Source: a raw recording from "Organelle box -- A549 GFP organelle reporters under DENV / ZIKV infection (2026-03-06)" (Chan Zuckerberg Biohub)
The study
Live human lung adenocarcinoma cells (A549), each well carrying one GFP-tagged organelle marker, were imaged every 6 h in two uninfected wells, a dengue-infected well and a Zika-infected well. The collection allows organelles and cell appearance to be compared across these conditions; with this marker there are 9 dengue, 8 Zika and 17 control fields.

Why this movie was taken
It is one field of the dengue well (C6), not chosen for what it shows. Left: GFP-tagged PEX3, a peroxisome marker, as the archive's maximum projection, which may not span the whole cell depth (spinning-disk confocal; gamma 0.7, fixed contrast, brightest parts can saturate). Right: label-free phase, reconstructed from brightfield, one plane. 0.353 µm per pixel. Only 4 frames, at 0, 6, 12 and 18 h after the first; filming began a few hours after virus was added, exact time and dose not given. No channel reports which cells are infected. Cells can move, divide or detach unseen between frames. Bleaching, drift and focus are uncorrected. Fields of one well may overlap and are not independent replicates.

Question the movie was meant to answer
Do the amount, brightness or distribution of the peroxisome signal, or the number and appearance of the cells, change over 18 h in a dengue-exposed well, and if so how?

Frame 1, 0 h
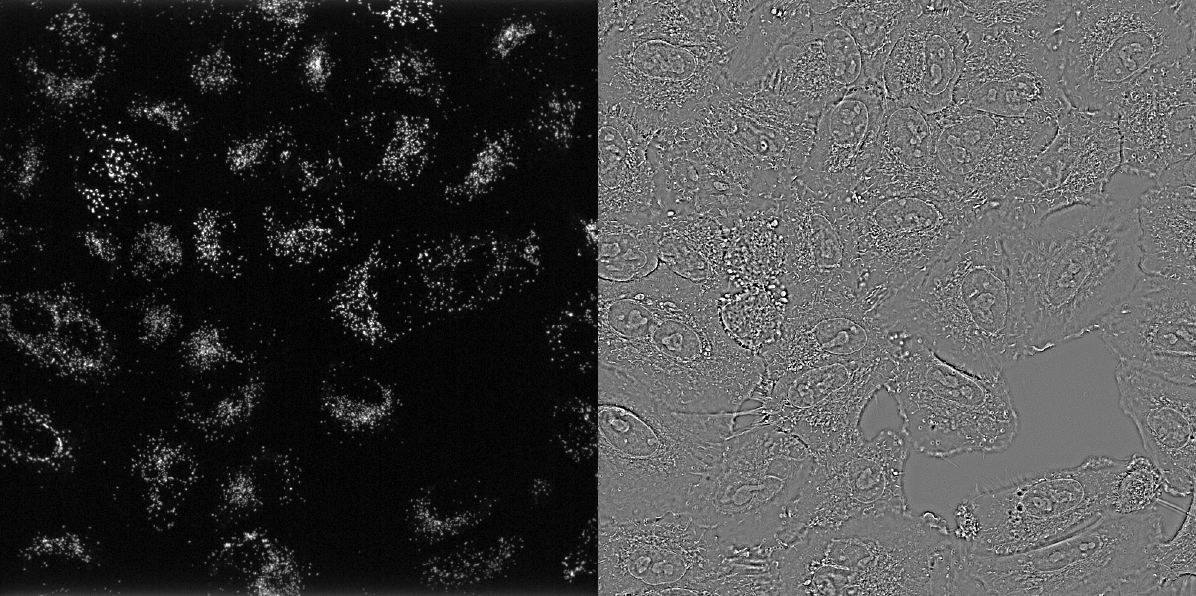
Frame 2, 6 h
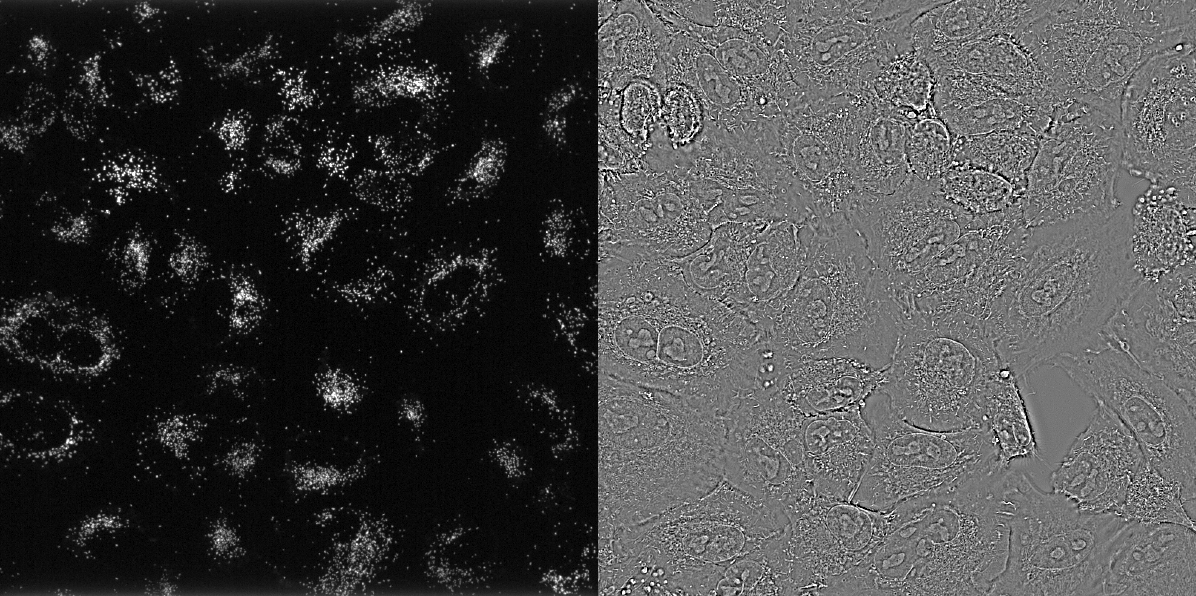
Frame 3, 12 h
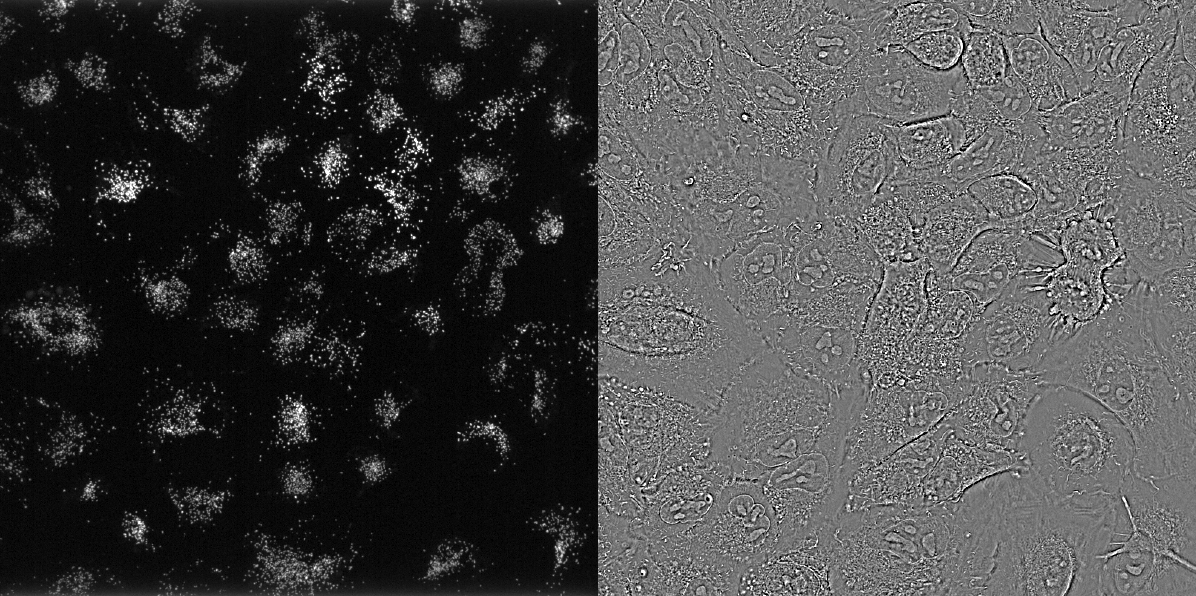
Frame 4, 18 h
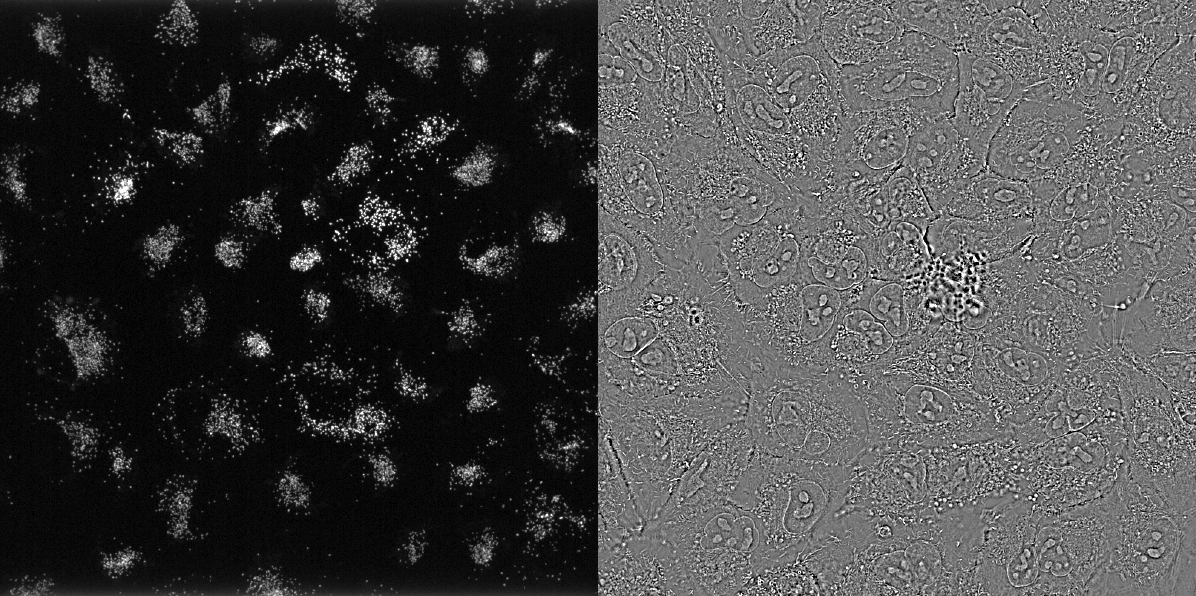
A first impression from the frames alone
Peroxisomes gather progressively into a single tight cluster beside the nucleus. Frames: GFP-PEX3 puncta go from loose crescents, rings and scattered fields at 0 h to compact clusters in many cells at 18 h, while remaining abundant. The earlier measurement gives 15, 27, 38 and 55% tight clusters; two other dengue-well fields reach about 70% and three uninfected fields stay near 26-38%. Knowledge: peroxisomes move on microtubules, and some flaviviruses gather replication membranes near the microtubule-organizing centre. Inference: exposure may shift transport toward the minus ends or reorganise the cell centre, so peroxisomes are relocated rather than destroyed. Crowding alone is a weak explanation because fields with free space also tighten. The difference could still be a well effect.

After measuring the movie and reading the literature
Peroxisomes bunch together in virus-exposed wells
Over 18 hours the peroxisomes of many human lung cells drew into a smaller patch in all 3 virus-exposed fields examined (2 dengue, 1 Zika) and in none of 3 uninfected fields, but with only two exposed and two control wells the virus is not proven to be the cause.

The decisive tests are missing: no infection marker, no inactivated-virus control, no replicate wells per virus. What can be shown is a change that tracks virus-exposed wells, not its cause.

Peroxisomes in the main field draw together. Rings, crescents and scattered fields at 0 h give way in many cells to compact patches at 18 h. The radius holding 80% of a cluster's signal falls 8.4, 7.55, 7.3, 6.3 µm. By a 6 µm threshold 21 of 46 clusters are tight at 18 h against 8 of 36, so 'many cells', not clearly 'most'. Patches look juxtanuclear in overlays, but nuclear position was not measured.

Three of three exposed fields tighten (two dengue, one Zika) and none of three uninfected fields does, under six segmentation settings. Together, tight clusters go from 16/93 to 56/114 in exposed fields and 19/77 to 20/100 in controls. Coded crops agree: 7/30 to 22/31 against 11/31 to 9/30. No single field drives it. At the level of fields the exact p is 0.10, and there are only two wells a side.

Several measurements are less kind. At 18 h the second dengue field (7.05 µm) equals one control (7.03), which began tight; the difference is in change, not always in level. Early, cruder measures were flat or contrary. The effect is weaker among widely spaced cells. Crowding remains a poor sole explanation: controls filled up without tightening, and the second dengue field tightened at a steady 19-23 clusters.

The maximum projection could contribute: taller cells or stacked organelles give a smaller footprint, and phase shows one plane. Saturation and spot sharpness do not explain the trend. Total GFP does not fall, but detected puncta drop in exposed fields and signal per cluster falls in the main field; merging of spots or some loss could do this. Relocation is therefore likely, not proven.

The best explanation is virus-driven reorganisation of the cell centre. In A549 cells West Nile and Zika replication membranes and ER gather on one side of the nucleus at the microtubule-organizing centre, with mitochondria following in West Nile (PMC13288479). Peroxisomes joining them would be new; known dengue and Zika work that I opened concerns peroxisome number. Dynein or minus-end transport is untested, and ER gathering has been reported as microtubule independent (PMC10754076).

Next: viral antigen and centrosome staining in these wells, comparison with antigen-negative neighbours, inactivated virus, full z-stacks, independent wells.

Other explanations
1) Well or plate effect, including virus-stock constituents without infection (about 20%). For: one well per virus. Against: the two exposed wells agree and the two control wells agree.
2) General stress, interferon response, or cells becoming taller/narrower (about 10%). For: dying cells and debris in exposed fields; a maximum projection shrinks if organelles stack in height. Against: debris also appears in controls at 18 h. Not testable with one phase plane.
3) Crowding (about 7%). For: clusters rise 36 to 46 in the main field; effect weaker at >=40 µm spacing. Against: control clusters also rise (21 to 30, 31 to 39, 25 to 31) without tightening; DENV6 stays at 19-23; extra slope persists at 31-40 µm (-0.34±0.09) and >=35 µm (-0.28±0.09).
4) Selective loss of peripheral peroxisomes (about 3%). For: detected puncta fall in exposed fields (3380 to 3273, 1771 to 1603, 3865 to 3327) but rise in controls with cell number; main-field signal per cluster falls 69 to 58. Against: signal per cluster rises in DENV6 (55 to 64) and ZIKV5 (57 to 60); dense spots merge, so puncta are undercounted.
5) Segmentation, focus or saturation (about 2%): opposed by checks.

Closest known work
Nearest: PMC13288479 (opened, passages): WNV and ZIKV in fixed A549; replication vesicles and ER, and mitochondria for WNV, gather on one side of the nucleus at the microtubule-organizing centre, HDAC6-dependent. Same cell line, geometry and rough timing. Differs: no peroxisome passage and no dengue data found, fixed cells. Left as new: peroxisome compaction, live, in dengue- and Zika-exposed wells. PMC10754076 (opened, passages): live ER gathering near the nucleus by flavivirus, stated independent of microtubules; no peroxisome passage returned. PMC8699624 (opened, passages): ZIKV viroplasm organised with centrosome and microtubules; no peroxisome passage. PMC6678468 (opened, passages): ZIKV cuts peroxisome number 60-70% at 48 h in astrocytes; number, not position. PMC8874546 (opened, passages): cites loss of peroxisomes with DENV, ZIKV, WNV and shows ZIKV capsid reduces abundance in A549; no clustering passage. PMC13548010 (opened, passages): review; returned passages concern size and number. PMC6598784 (not opened, abstract): RSV draws mitochondria to the organizing centre via dynein.

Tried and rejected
Punctum spacing and counts: insensitive because dense spots merge, and partly contrary. Half-signal area without removing faint fragments: not monotone in DENV4, contrary in DENV6; after removing fragments and varying settings the r80 trend is stable, a choice made after seeing a check. Phase granularity near GFP as a sign of general cytoplasmic retraction: falls in exposed (1.67 to 1.33) and control (2.06 to 1.76) fields alike. Not run: nuclear position of clusters (nuclei not segmented). Not opened: ZIKV_0, DENV_5, DENV_7, uninfected2_8 (five-movie limit), so the first reader's second dengue field at about 70% was not checked.

